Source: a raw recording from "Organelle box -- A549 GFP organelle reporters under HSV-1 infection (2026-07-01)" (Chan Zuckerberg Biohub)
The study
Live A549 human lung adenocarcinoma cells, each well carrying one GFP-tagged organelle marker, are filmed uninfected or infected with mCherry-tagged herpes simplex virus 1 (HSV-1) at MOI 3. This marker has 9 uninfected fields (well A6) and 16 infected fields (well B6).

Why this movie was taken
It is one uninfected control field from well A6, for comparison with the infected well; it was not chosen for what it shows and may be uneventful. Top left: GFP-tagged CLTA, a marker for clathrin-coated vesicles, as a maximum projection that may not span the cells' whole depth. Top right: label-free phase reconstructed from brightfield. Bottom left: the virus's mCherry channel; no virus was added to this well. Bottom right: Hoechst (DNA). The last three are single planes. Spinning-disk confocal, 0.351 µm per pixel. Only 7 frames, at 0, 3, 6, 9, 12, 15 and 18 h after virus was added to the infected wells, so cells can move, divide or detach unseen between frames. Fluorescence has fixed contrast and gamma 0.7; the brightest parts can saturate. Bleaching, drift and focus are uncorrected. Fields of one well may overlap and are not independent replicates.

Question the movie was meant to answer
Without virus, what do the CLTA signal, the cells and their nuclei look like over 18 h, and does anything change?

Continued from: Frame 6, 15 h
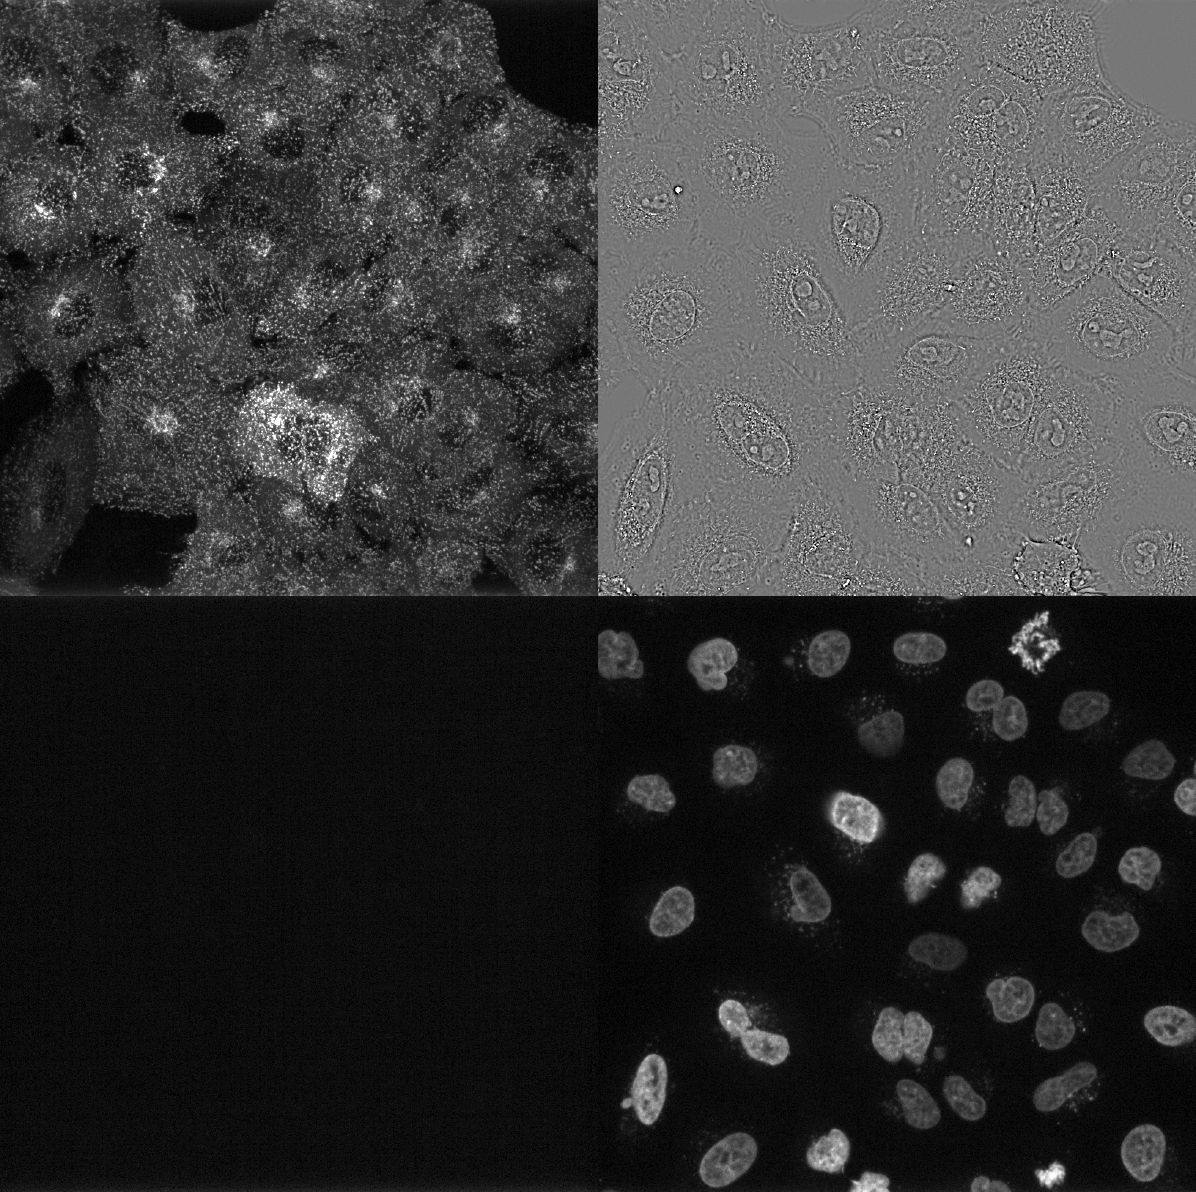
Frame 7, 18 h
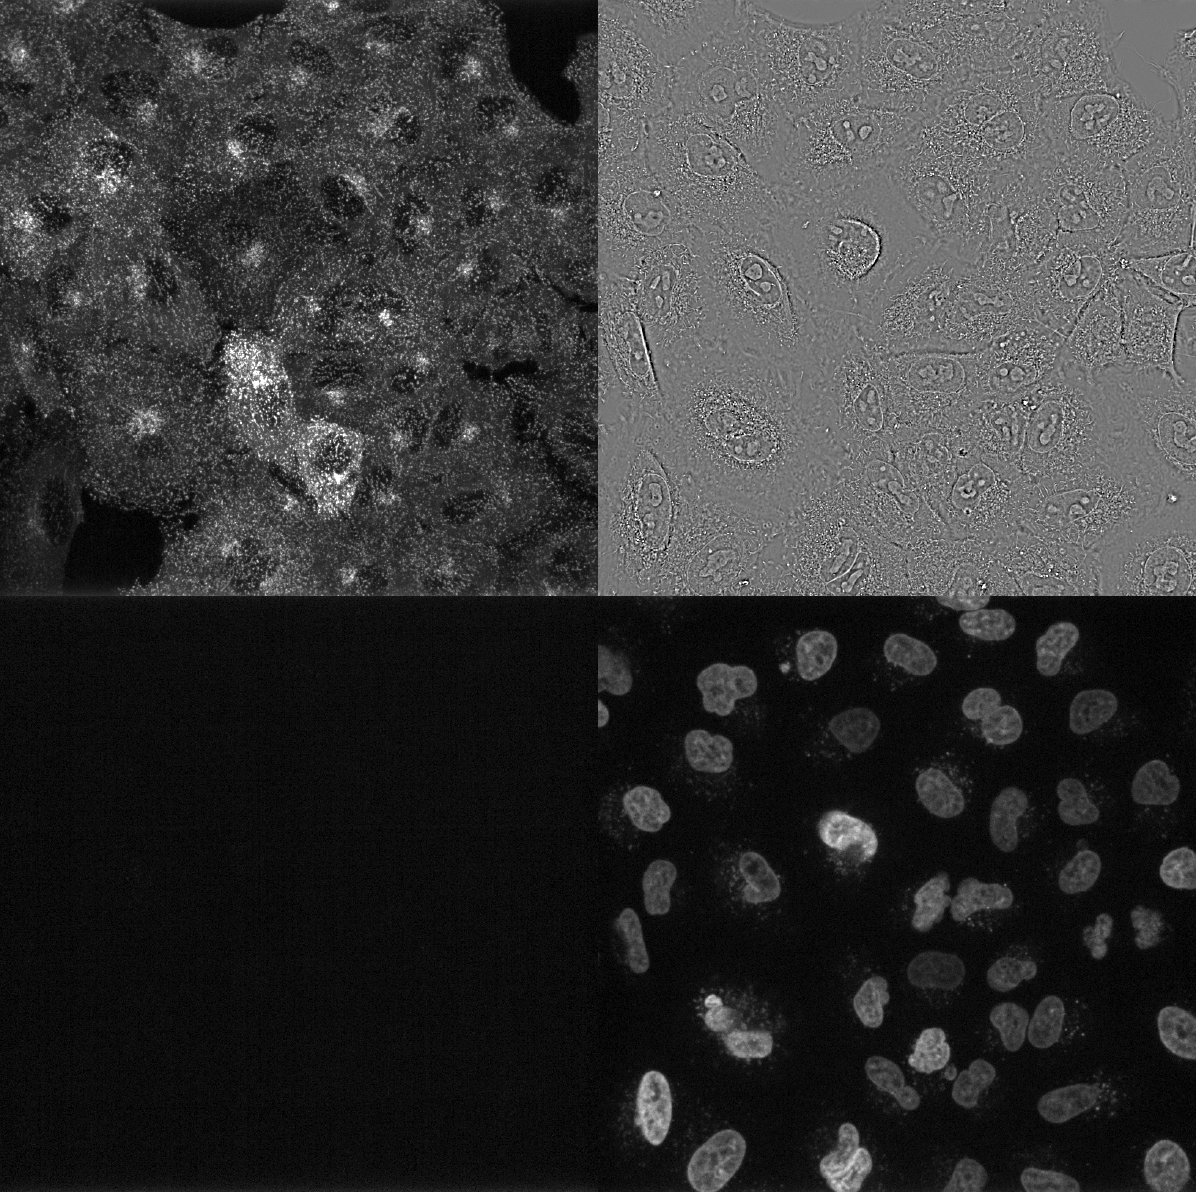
The CLTA-rich cell has completed division. Its two abutting nuclei now lie in separate cells, each unusually rich in CLTA with its own cluster, so the binucleate and cleft-nucleus readings can be dropped. Both sisters evidently inherited the clathrin pool or high marker expression. The small chromatin body seen at 15 h now lies beside one of them and may be a micronucleus.

The rosette has gone and two smooth nuclei lie nearby, probably its daughters. The compact-chromatin cell at the lower edge has also left mitosis, with a smooth nucleus in its place and any sister perhaps outside the field. Near the right side, a kidney-shaped nucleus has been replaced by two small, crumpled ones in angular, partly retracted cells, fitting a division missed between frames. The mid-field daughters' nuclei have enlarged but keep irregular, lobed outlines.

One bright nucleus now bends around a CLTA cluster. Its cell is domed only there and otherwise spread into a wide, CLTA-poor lamella, so it is not rounding for mitosis. The lower-left cell that has had several nuclear lobes since early in the movie still groups them around one CLTA cluster, now with a bright fragment; no recent division accounts for it.

Over 18 h, repeated division crowded the sheet while clathrin's two-pool layout persisted and mCherry stayed dark. Mitotic rounding, lobed nuclei and transient CLTA changes therefore belong to the uninfected baseline.

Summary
In these uninfected A549 cells, clathrin coats continually assemble and disassemble on membranes. CLTA at 3 h intervals therefore shows where the pool sits: scattered puncta, probably coated pits and vesicles, plus a juxtanuclear cluster, probably at the trans-Golgi and endosomes. Interphase cells kept both from 0 to 18 h.

The cells changed more than the marker. Open islands covering about 52% of the field at 0 h merged into a nearly closed sheet (92% at 15 h, 94% at 18 h), through division, spreading and probably cells moving in. One cell was in mitosis at 3 h and divided by 6 h. From 9 h divisions were frequent: condensed chromosomes, rounding, blebbing, then small crumpled nuclei that re-expanded as the daughters flattened. Blebbing bodies at 9 h had become two interphase cells by 12 h. The CLTA-rich cell had two abutting nuclei at 15 h and was two CLTA-rich cells by 18 h.

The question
The movie answers this clearly for layout, partly for amount and dynamics. Without virus, CLTA stays in puncta and juxtanuclear clusters (0, 6, 9, 15 and 18 h), interphase nuclei keep clear nucleoli, often with lobed outlines, and mCherry stays dark. Spot density and sharpness hold steady, while spot contrast falls about 17%. Median nuclear Hoechst falls about a third, mostly after 9 h. Three other fields of this well show similar losses, so bleaching, dye dilution or focus are likelier causes than reorganisation. What changes most is cell density, mitotic state (9 and 15 h) and shape. I saw no clear death, though detachment between frames could be missed. Infected cells must be judged against this: brief rounding, blebbing and lobed nuclei occur here without virus, whereas in one infected field rounding was widespread and cell cover fell from 81% at 3 h to 46% at 15 h. It is one field, and trafficking rates cannot be read at this interval.

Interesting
1. The CLTA-rich cell stayed at least 2.7 to 3 times brighter than its neighbours for 18 h and both daughters inherited this. It may reflect stably higher marker expression, or simply shared protein. Inheritance is clear; the cause is not. Sorting bright cells and following clones, with pulse-labelled CLTA, would separate these.

2. Two cells, one in the far-lower-left group and one in the upper island, keep paired or lobed nuclei around a single CLTA cluster from 3 to 18 h without visibly dividing. They could be binucleate, cell-cycle-arrested cells. Two other cells that looked like this became separate cells between 12 and 15 h, so nuclear shape alone does not predict arrest. The lower-left cell was already lobed early, so its 18 h fragment need not come from a recent segregation error. Moderately sure; 3D imaging, membrane labelling, DNA content and p21 staining would test it.

3. Divisions were sparse before 6 h and frequent from 9 h. This could be recovery from plating or medium change, or chance. Chance gains weight from three other fields of this well: one has condensed mitotic chromosomes at 3 h, another at 6 h, and a third none clear before 12 h. Low confidence; count mitoses across all nine fields and other wells, with a cell-cycle reporter and shorter intervals.

